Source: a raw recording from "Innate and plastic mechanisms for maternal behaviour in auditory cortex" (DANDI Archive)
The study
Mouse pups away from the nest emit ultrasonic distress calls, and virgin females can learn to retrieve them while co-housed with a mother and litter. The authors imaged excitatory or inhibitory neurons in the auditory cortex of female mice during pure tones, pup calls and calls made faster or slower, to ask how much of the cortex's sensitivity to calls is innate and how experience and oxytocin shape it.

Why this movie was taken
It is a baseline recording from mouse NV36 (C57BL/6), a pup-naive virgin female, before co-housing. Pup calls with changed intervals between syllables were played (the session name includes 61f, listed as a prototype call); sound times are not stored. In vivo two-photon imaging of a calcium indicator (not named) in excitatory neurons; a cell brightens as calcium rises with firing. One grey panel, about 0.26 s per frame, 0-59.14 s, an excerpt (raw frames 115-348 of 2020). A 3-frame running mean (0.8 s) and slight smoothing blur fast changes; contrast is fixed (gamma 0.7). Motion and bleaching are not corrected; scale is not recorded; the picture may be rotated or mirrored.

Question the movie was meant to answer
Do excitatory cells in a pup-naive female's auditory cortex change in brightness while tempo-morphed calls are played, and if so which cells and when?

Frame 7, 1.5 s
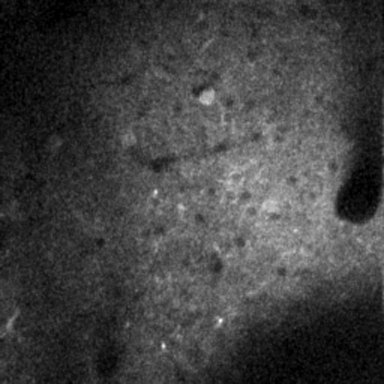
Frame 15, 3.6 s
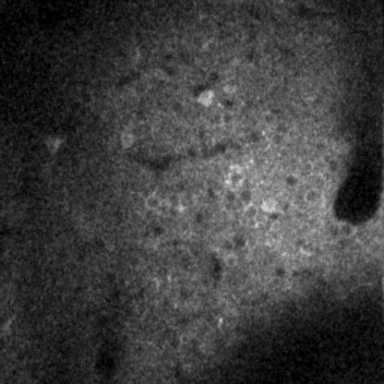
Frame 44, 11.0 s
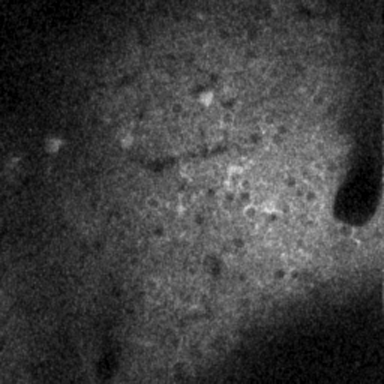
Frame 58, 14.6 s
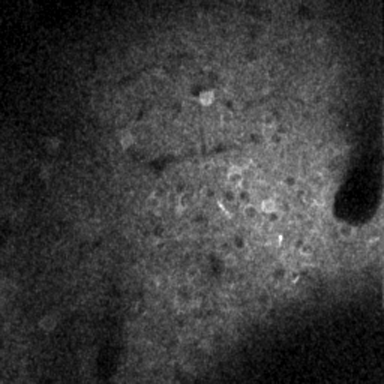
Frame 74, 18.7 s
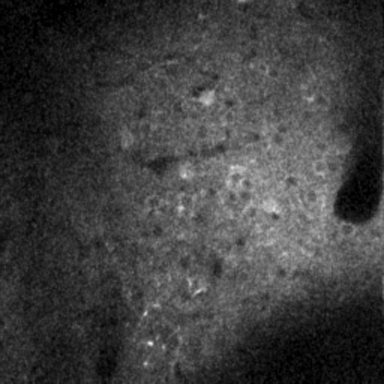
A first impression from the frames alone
A compact neurite rises six times at nearly regular intervals of about ten seconds. Frames, from the notes: onsets near 1.5, 11.8, 21.6, 32.1, 42.1 and 52.6 s, spaced 9.8-10.5 s, while strong somatic bursts show no such timing. Two rises are weak and one falls in displaced tissue. Inference: a repeated sound or a slow internal rhythm could time it. In another excerpt from this mouse the spot reportedly flared only twice, about 30 s apart, which argues against a fixed clock unless the stimulus changed.

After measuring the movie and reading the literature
A speck of neurite lights every ten seconds
In the hearing cortex of one mouse with no pup experience, one small piece of nerve-cell branch brightened six times in a minute, about 10.2 seconds apart, which fits a sound repeated every 40 camera frames, although the sound times that would prove this were not stored.

The decisive test, alignment to the sounds, cannot be run: sound times are not stored. What follows is timing seen in one neurite of one mouse, and a cause inferred from it.

A bright, elongated speck beside a triangular neuron in the auditory cortex of a pup-naive female rises six times in a minute, once at each of six points on a regular grid. Half-rises are 9.84 to 10.55 s apart, with a fitted period of 39.89 camera frames and jitter of half a frame. Five rises are clear. The fourth is weak and falls while tissue is displaced by about three pixels. Global light and motion do not explain the rises. A three-frame average cannot make a 40-frame period, and none of 2971 other places processed alike rises at all six points so strongly. The excerpt does limit the claim to six of perhaps fifty trials.

The reader suggested a repeated sound or an internal rhythm. I favour sound, at about 80%. The call sessions last 2020, 1220 and 820 frames, each a multiple of 40 plus 20. The session name lists five numbers, and fifty trials would fit five stimuli. Both are inferences.

A second baseline recording of the same mouse gives the best independent support. The same speck flares twice, 119.6 frames apart and within about three frames of the same grid; chance gives 0.004, with tolerances chosen afterwards. The reader took these flares as evidence against a clock. They can be read as the same clock with a response on some trials. But the speck is silent at four of six points there, and the flares start about 0.6 s later in phase. Stimulus selectivity would explain this and is untested.

Several measurements go against a wider claim. Whole-field activity shows no 40-frame peak in any of six movies. In this movie only 7.7% of 117 local onsets fall near the grid, below the 15% expected. A period search finds high-scoring sites at arbitrary periods in two other movies, 10.6 at 36 frames and 9.0 at 35. Here the score peaks at 40. No convincing locked site was found in the other three mice.

The triangular soma joins only the last two rises, so the parent cell is unknown. Sound-evoked calcium in auditory cortical dendrites is established; the nearest paper opened is PMC9233502, with PMC5614559 for axonal boutons. The source paper could not be opened. What remains is one ordinary-looking example and a possible trial clock for a dataset without sound times.

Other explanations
1. Intrinsic slow rhythm, about 7%. For: regular in this excerpt, no sound log. Against: period equals 40 acquisition frames within 0.3%; a second recording keeps 120-frame spacing and a similar phase relative to its own start.
2. Chance regularity among many flickering sites, about 6%. For: over 100 onsets to choose from, post-hoc choice, and other movies give high scores at arbitrary periods. Against: p = 3.5e-5 before site correction, score peaked at 40 here, and the second recording (p = 0.004).
3. Trial-locked non-acoustic cue (click, shutter, arousal), about 6%. For: cannot be excluded without the log. Against: one site only, silent on 4 of 6 grid points in the second movie.
4. Motion, depth, light or processing artefact, about 1%. For: the weakest rise is in displaced tissue. Against: weak correlations with shift and light. A 3-frame running mean blurs onsets by about a frame but cannot create a 40-frame period, and 2971 other places under the same processing show nothing comparable.

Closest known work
Nearest opened: PMC9233502 (passages). Same: two-photon sound-evoked calcium in individual dendrites of layer 2/3 mouse auditory cortex. Differs: sparse GCaMP6f, anaesthetised, tones after fear conditioning. Left as new: only the instance, one neurite in one pup-naive female during tempo-morphed calls, and the trial clock inferred from it.
PMC5928246 (passages). Same: sound-evoked and local dendritic and spine transients in mouse auditory cortex. Differs: single labelled cells in behaving mice, no pup calls in the passages read.
PMC5614559 (passages). Same: sound-evoked calcium in small neurites (thalamocortical boutons), locally heterogeneous. Differs: thalamic label, tones.
PMC8387235 (passages). Same: pup-call responses in virgin auditory cortex. Differs: single units and photometry.
PMC13321355 (passages). Same: pup calls and maternal experience. Differs: c-Fos mapping.
PMC11538960 (abstract only). Two-photon responses to vocalisations in developing cortex.
PMC7677212 (source, could not be opened). Same preparation and stimuli by the record's abstract; subcellular data unknown.

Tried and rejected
Whole-field epoch folding: no 40-frame peak in 6 of 6 movies. Phase histogram of local onsets: no locking in this movie, 7.7% against 15% expected; 21.2% in the second recording and 21.5% in NV39, not tested for significance. EV06 site (210,96), three onsets at phases 5, 3, 0: dropped, as its five grid rises are -2.1, -0.7, 10.7, 1.1, 5.4. NV39 site (138,166), score 7.3 at period 40: not accepted, since period 36 scores 10.6 in that movie. The second-lowest-rise search does not recover the spot in rec_15980921, as expected with 2 of 6 responses. Motion or global light as cause: rejected. Ring-shaped cell below the spot as parent: its trace lacks the six rises. Triangular neuron as parent: silent for the first four rises. Tone movie: large vessels match without a flip, somata do not, so the spot could not be located. The first timing script failed, rerun as a check.

